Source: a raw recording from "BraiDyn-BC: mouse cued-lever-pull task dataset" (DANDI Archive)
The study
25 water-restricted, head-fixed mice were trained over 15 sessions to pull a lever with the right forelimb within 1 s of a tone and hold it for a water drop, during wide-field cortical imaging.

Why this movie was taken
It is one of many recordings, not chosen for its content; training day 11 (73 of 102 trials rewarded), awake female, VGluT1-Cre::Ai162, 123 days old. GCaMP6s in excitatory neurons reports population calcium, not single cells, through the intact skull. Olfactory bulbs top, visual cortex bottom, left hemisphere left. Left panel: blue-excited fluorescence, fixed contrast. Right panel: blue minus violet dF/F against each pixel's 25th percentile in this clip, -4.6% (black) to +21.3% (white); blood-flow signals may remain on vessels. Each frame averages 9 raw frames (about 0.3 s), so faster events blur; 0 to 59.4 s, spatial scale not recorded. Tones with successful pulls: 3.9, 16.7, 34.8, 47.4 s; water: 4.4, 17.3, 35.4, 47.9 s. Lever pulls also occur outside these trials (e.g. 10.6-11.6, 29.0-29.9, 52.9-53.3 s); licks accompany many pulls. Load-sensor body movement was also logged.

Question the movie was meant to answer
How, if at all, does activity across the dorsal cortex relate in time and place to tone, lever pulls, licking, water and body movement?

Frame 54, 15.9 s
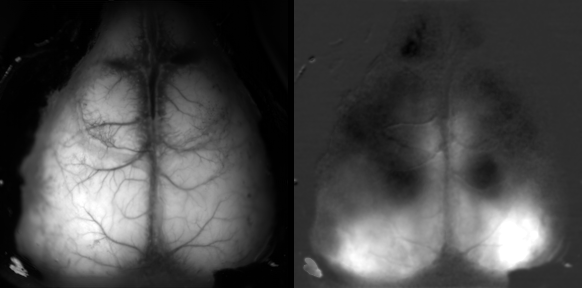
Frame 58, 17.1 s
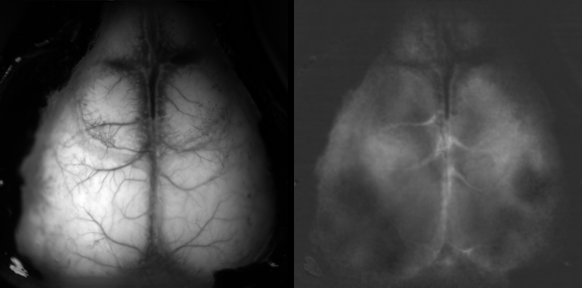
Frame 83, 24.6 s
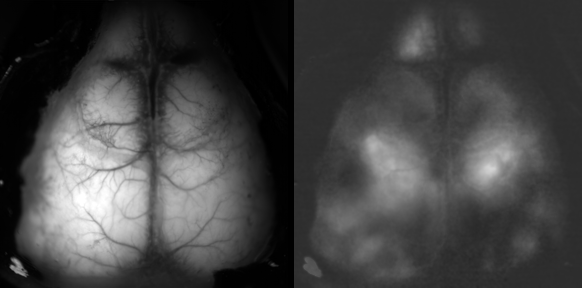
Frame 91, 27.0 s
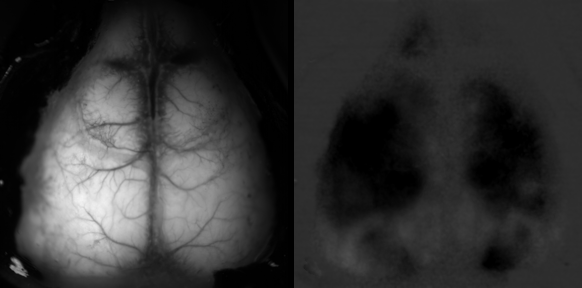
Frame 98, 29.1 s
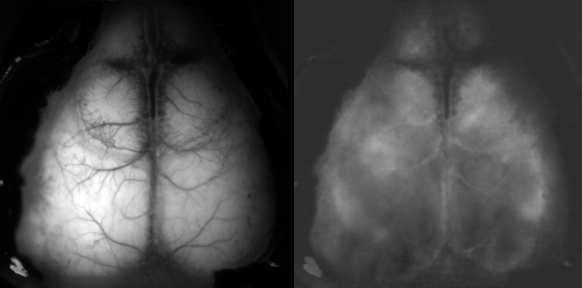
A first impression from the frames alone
Abrupt, bilateral, very large visual-cortex surges while the mouse is nearly still. Seen in frames and earlier measurements: three times, visual cortex on both sides rises steeply, by 32.4 s going from below reference to over 21% in one 0.3 s step. It brightens more than any pull, tone or reward response in the clip and collapses within about 0.6 s. Retrosplenial and medial frontal cortex join, while limb and trunk cortex does not. Body movement is a tenth to a fifth of average. No listed event precedes the surges, and all three fall between 15 and 33 s. Inference: a still-state synchronous event, an eye or eyelid movement, an unlisted light, or abnormal synchrony in a GCaMP6s line. The spatial restriction and raw-fluorescence rise argue against a blood-flow subtraction error.

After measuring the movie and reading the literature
Brief both-sided visual-cortex bursts, mostly at low movement
Three times in one minute, while a head-fixed mouse was almost still, the visual cortex on both sides flared with calcium activity for under a second; 13 similar, mainly visual flares appear across five other one-minute movies, but their trigger, such as an eye movement, could not be tested here.

The cause could not be tested: the eye, eyelid and face videos, unaveraged traces and electrophysiology are not in this material. What follows is the description.

All 3 of 3 surges are there. At 15.9, 26.4 and 32.4 s visual cortex on both sides brightens to 14-20% (side means) for 0.6-0.9 s and then dips. No other moment of the clip reaches this level. Limb cortex hardly changes. Retrosplenial cortex joins clearly in two of three, and only the third surge rises in one 0.3 s step.

Projection and averaging did not create them. The panel is a single camera plane, so no depth projection is involved. Averaging nine raw frames blurs timing, so the true width may be shorter and the peak higher; it cannot add a two-sided rise. The subtraction is not to blame: raw blue rises equally while derived violet moves under one point, and frames shift by at most 0.05 px. The background is slightly up at 32.4 s, most simply scattered fluorescence. The one-minute excerpt sets the baseline and supplies only three events, so no rate or clustering can be claimed from this movie.

In five other movies from four mice, 13 of 31 short surges are selective for visual over limb cortex, at least two per movie. The other 18 include limb cortex, and in one movie most coincide with pull or lick onset. Selective surges fall at lower movement than shifted times predict: 16 surges, 0.63 against 1.28, p 0.001; without this movie, 0.74 against 1.34, p 0.014. But near-stillness as such does not replicate (2 of 13 against 1.4 expected), one movie shows no movement difference, and four of seven equally still bins in this movie have no surge. The claim therefore narrows to lower movement, in these six clips of five VGluT1-Cre::Ai162 mice.

The paper describes darkness and an eye shield, making external light unlikely but not excluded. Epileptiform events in other GCaMP lines are mainly antero-lateral, also unlikely here but untested. Saccade or blink responses and quiet-state bursts remain; V1 answers saccades without retinal input, yet eye movements did not track the occipital pattern in waking mice in the nearest paper. I cannot rank them.

That nearest paper, PMC9653484, shows the same occipital-retrosplenial map mainly in REM sleep. What is left as new is a description of sub-second waking surges in this dataset, which the source paper does not mention in the passages read. I rate it an ordinary self-generated visual-network event, useful mainly as a warning that low-movement periods are not a quiet baseline for visual cortex.

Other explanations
1) Light reaching the eye (about 10%): a visual response would look like this. Against: darkness and eye shield by design, unequal left/right size at 15.9 s (13.6 against 18.1) and in other mice, irregular times. Not excluded: excitation light leaking to the eye at a blink; small background rises at 32.4 s are most simply scattered fluorescence.
2) Epileptiform event (about 8%): for: >10% dF/F, brief, bilateral, in 5 mice; and the 3/min rate here (0.05 Hz) is only about half the published lower bound of 0.1 Hz, while other4 reaches 9/min (0.15 Hz). Against: published events are antero-lateral, usually small or absent in visual cortex (PMC5604087), and maps here vary (r -0.52 to 0.88 to the 32.4 s surge). No electrophysiology.
3) Blood-flow, motion or lamp artefact (about 4%): violet nearly flat, shift <=0.05 px, limb cortex not involved.
4) Preparation for the next pull or tone: could fit 15.9 s (0.8 s before tone), not the other two (2.4-2.6 s).
5) Microsleep/REM-like pattern (about 3%): map resembles PMC9653484; no EEG, and the mouse pulls and licks within seconds.

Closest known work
Nearest: PMC9653484 (opened, passages): widefield GCaMP, head-fixed mice; occipital plus retrosplenial high and sensorimotor low, dominant in REM, transient in NREM, less frequent in wake. Same map; differs in EEG-staged sleep, with no sub-second waking surge described in the passages read. PMC12894671 (opened, passages): awake voltage imaging, 5-Hz bouts in V1, with retrosplenial bouts shown for evoked ones; spontaneous median 480 ms after drug; similar areas and duration. PMC9534749 (opened, passages): saccade responses of V1 units after retinal block. PMC10506534 (opened, passages): saccade-responsive visual neurons, including Ai162 crosses, judged non-visual; only about 5% of neurons under grey screen. PMC5604087 (opened, passages): epileptiform events, mainly antero-lateral. PMC6331430 (abstract only): slow large fluctuations in quiet wakefulness. Left as new: only the description of sub-second, visual-selective surges at lower movement in this line and task.

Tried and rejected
Could not be run: eye/face alignment, 30 Hz width, 5-Hz rhythm, EEG, light log. Came out against: "near-still" as a general rule (2 of 13 other-movie surges in <=0.3 bins against 1.4 by chance); in other3 surge movement was not low (1.30 against 1.25, p 0.61); single-movie tests for other4, other5 and other6 were not significant (p 0.11, 0.08, 0.20), those for main and other2 were (0.012, 0.046). "All three in one 0.3 s step" (1 of 3). Map match is weaker than I first wrote: r >0.7 in 20 of 31 other-movie surges, lowest -0.52, unregistered brains. Clustering at 15-33 s not meaningful with n=3. Rejected as cause: motion, subtraction error, global lamp change. Detector thresholds and the selectivity cut (limb change under a quarter of visual change) were chosen after seeing the data.

